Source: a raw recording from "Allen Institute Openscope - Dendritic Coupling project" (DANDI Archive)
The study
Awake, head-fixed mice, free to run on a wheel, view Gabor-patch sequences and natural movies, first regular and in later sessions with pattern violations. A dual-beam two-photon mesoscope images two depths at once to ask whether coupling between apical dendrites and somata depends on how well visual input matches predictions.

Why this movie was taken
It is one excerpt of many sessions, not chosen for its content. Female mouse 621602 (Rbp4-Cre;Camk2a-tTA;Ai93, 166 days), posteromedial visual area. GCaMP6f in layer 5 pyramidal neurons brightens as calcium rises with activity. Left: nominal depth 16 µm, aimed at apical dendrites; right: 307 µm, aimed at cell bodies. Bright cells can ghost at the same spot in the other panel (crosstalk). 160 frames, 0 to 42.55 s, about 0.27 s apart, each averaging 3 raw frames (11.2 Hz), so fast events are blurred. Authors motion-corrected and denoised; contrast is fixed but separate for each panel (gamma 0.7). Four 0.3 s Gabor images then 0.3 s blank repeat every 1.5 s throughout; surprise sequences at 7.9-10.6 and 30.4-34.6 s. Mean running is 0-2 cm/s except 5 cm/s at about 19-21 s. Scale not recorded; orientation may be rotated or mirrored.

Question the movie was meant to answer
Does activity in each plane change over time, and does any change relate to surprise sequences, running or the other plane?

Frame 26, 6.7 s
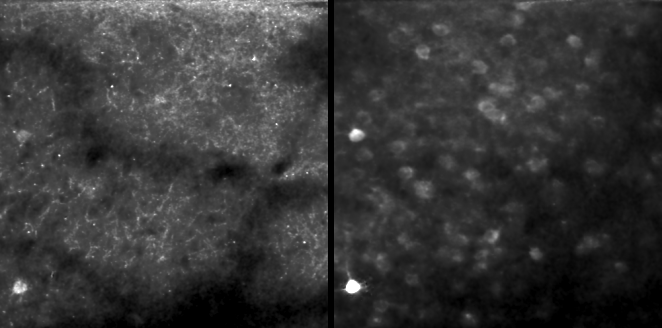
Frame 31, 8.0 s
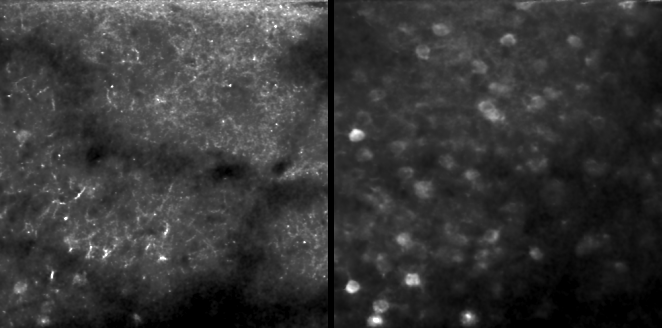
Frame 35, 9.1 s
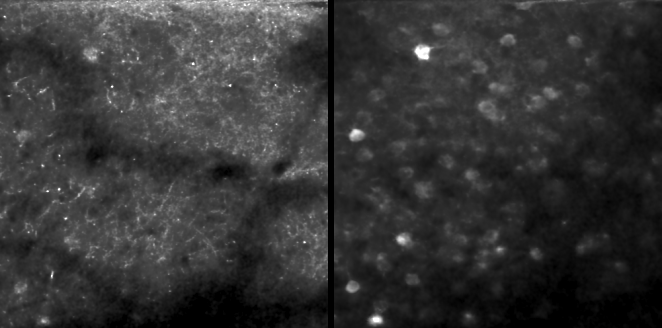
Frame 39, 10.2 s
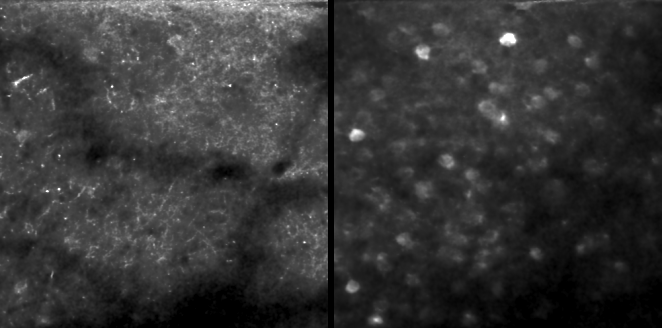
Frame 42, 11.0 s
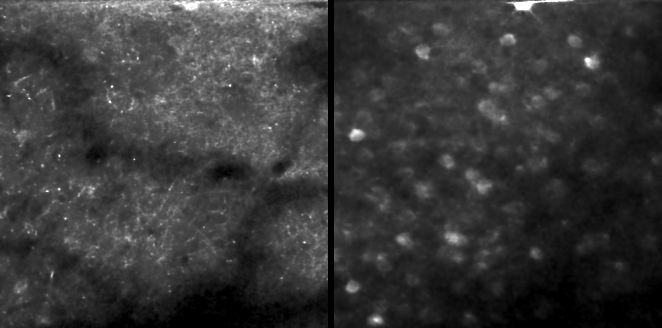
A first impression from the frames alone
Soma recruits two tuft branches in strong events but not in a weaker one. Frames: soma and both segments brighten together from 28.4 s and again at 30.2 s, when the soma saturates. Near 6.2 s the soma brightens somewhat less and both segments stay dark. All segments go dark before the soma has recovered. Established: weaker somatic events often fade before the tuft. Inference: this looks like graded or threshold coupling in one neuron, caught just before the second surprise window.

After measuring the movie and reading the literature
A cell-body calcium event that skips its tuft
One cell body brightened three times; two thin dendrite pieces near the brain surface that very probably belong to it lit up with the two taller flashes and stayed dark during the first, which peaked lower but carried about as much total signal as the second.

Layer 5 neurons have a deep cell body and a tuft near the surface. Whether somatic activity reaches the tuft is what this dataset was made to study. In this clip one soma fires three main events. Two segments, 29 and 73 px from the soma position, rise with the second and third and stay essentially dark in the first: 1 of 3 events, one cell. In event 1 the soma reached 0.77 of its event-2 peak and the segments no more than 2% of their event-3 response; masks built from event 2 alone agree.

What could have produced this artificially? The segments lie away from the soma's ghost, position is stable to 0.3 px and no focus jump is seen. These are single planes, so there is no depth projection. Averaging three raw frames blurs onset and could hide a burst, but could not erase an event this large. The authors' denoising could shrink an isolated event; slow creep before event 2 hints at smear, though other isolated dendritic events survive. This needs the undenoised data. The excerpt is 480 of 44,124 raw frames, so no event rate can be given.

The pairing is inferred. This soma is the clear best match and shifted controls never equal it, but it rests on two coincidences and no dendrite was traced. The soma footprint agrees between events (0.93-0.97), apart from 0.87 with one dim onset frame.

The first reader's interpretation is half right. Nothing is graded; the three points look all-or-none. 'Weaker' is true of the peak, but over equal windows events 1 and 2 carry the same summed soma signal (0.97 and 0.95) and nearly equal inferred peak activity. This speaks against a simple burst account, though a peak threshold remains possible. The tuft's early rise in event 2 is weak evidence, because most other pairs show it too. Rate, tuft input and inhibition are all untested, and no link to surprise can be tested.

None of five other movies gave a clean repeat; across 8 paired somata this is the only dark-tuft case among 19 large soma events, in pairs selected for coupling. The same cell could not be followed across days.

The nearest paper opened, PMC6974354, already reports that 39% of V1 layer 5 somatic events are not detected in the tuft, sometimes relatively large ones, with sibling branches acting together. What is left is one example in PM, worth following only by plotting tuft response against somatic peak, sum and rise across the whole session.

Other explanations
1. Segments belong to another cell that twice fired with this soma. About 13%. For: no traced link, match from two events, other cells active then. Against: clear best partner, shift null never as high.
2. Event 1 comes from an overlapping different body. About 6%. For: darker centre and brighter right rim in event 1, and 0.87 correlation with frame 113; this rival did explain the rec_15983912 candidate. Against: 0.93-0.97 with the other frames, centroids within about 1 px.
3. Denoising removed or shrank a real tuft event. About 7%. For: pre-event creep shows possible temporal smear. Against: isolated dendritic events survive, e.g. (235,127) at frames 23 and 99. Undenoised data needed.
4. Focus or position shift. About 3%. Against: checks.
5. Crosstalk: under 1% for L and R; the true ghost is at (161,238), away from both.
6. Within the main explanation: event 1 entered other, unmatched branches. Not excluded. A spot at (125,227) follows event 1 (r 0.93) and not events 2-3, but 14 such spots lie within the 3-40 found with shifted templates.
7. Surprise stimulus: events 2 and 3 peak about 1.8 and 0.2 s before the second surprise window, event 1 before the first. Untestable with three events.

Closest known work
PMC6974354 (opened), Francioni et al. 2019, L5 neurons in awake mouse V1. Same: almost all tuft events accompany soma events; sibling branches act together (r 0.92); 39% of somatic events are not detected in the tuft, mostly small, but relatively large ones missing distally are also reported (text on Figure 3, Videos 1-2). Differs: V1, traced neurons, semi-simultaneous imaging, mainly GCaMP6s for coupling, gratings. Left as new: only a PM example with simultaneous planes; no new principle.
PMC10860604 (opened in part): related stimulus, V1, soma and dendrites in different neurons.
PMC10192216 (not opened): earlier OpenScope dataset.
PMC4358988 (not opened): mouse V1 L5 coincidence detection through bursting.

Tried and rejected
First script failed on an import. Loose pair searches gave many matches from single co-active moments or overlapping cells. The stricter search kept 10 pairs here (shift null mean 0.07, maximum 1). (503,118), also flagged as a miss, was not counted: its tuft match is inconsistent over seven soma events and it lies beside another cell, so mixing is likely (inference). rec_15983912 candidate rejected on footprints. Withdrawn after equal-window and deconvolution checks: that event 1 is longer with more total signal, that event 2 is more burst-like, and that tuft brightness at frame 107 argues strongly against a somatic threshold. Trunk-stub comparison: brighter in event 2 than event 1, but event 3 resembles event 1, so uninformative.

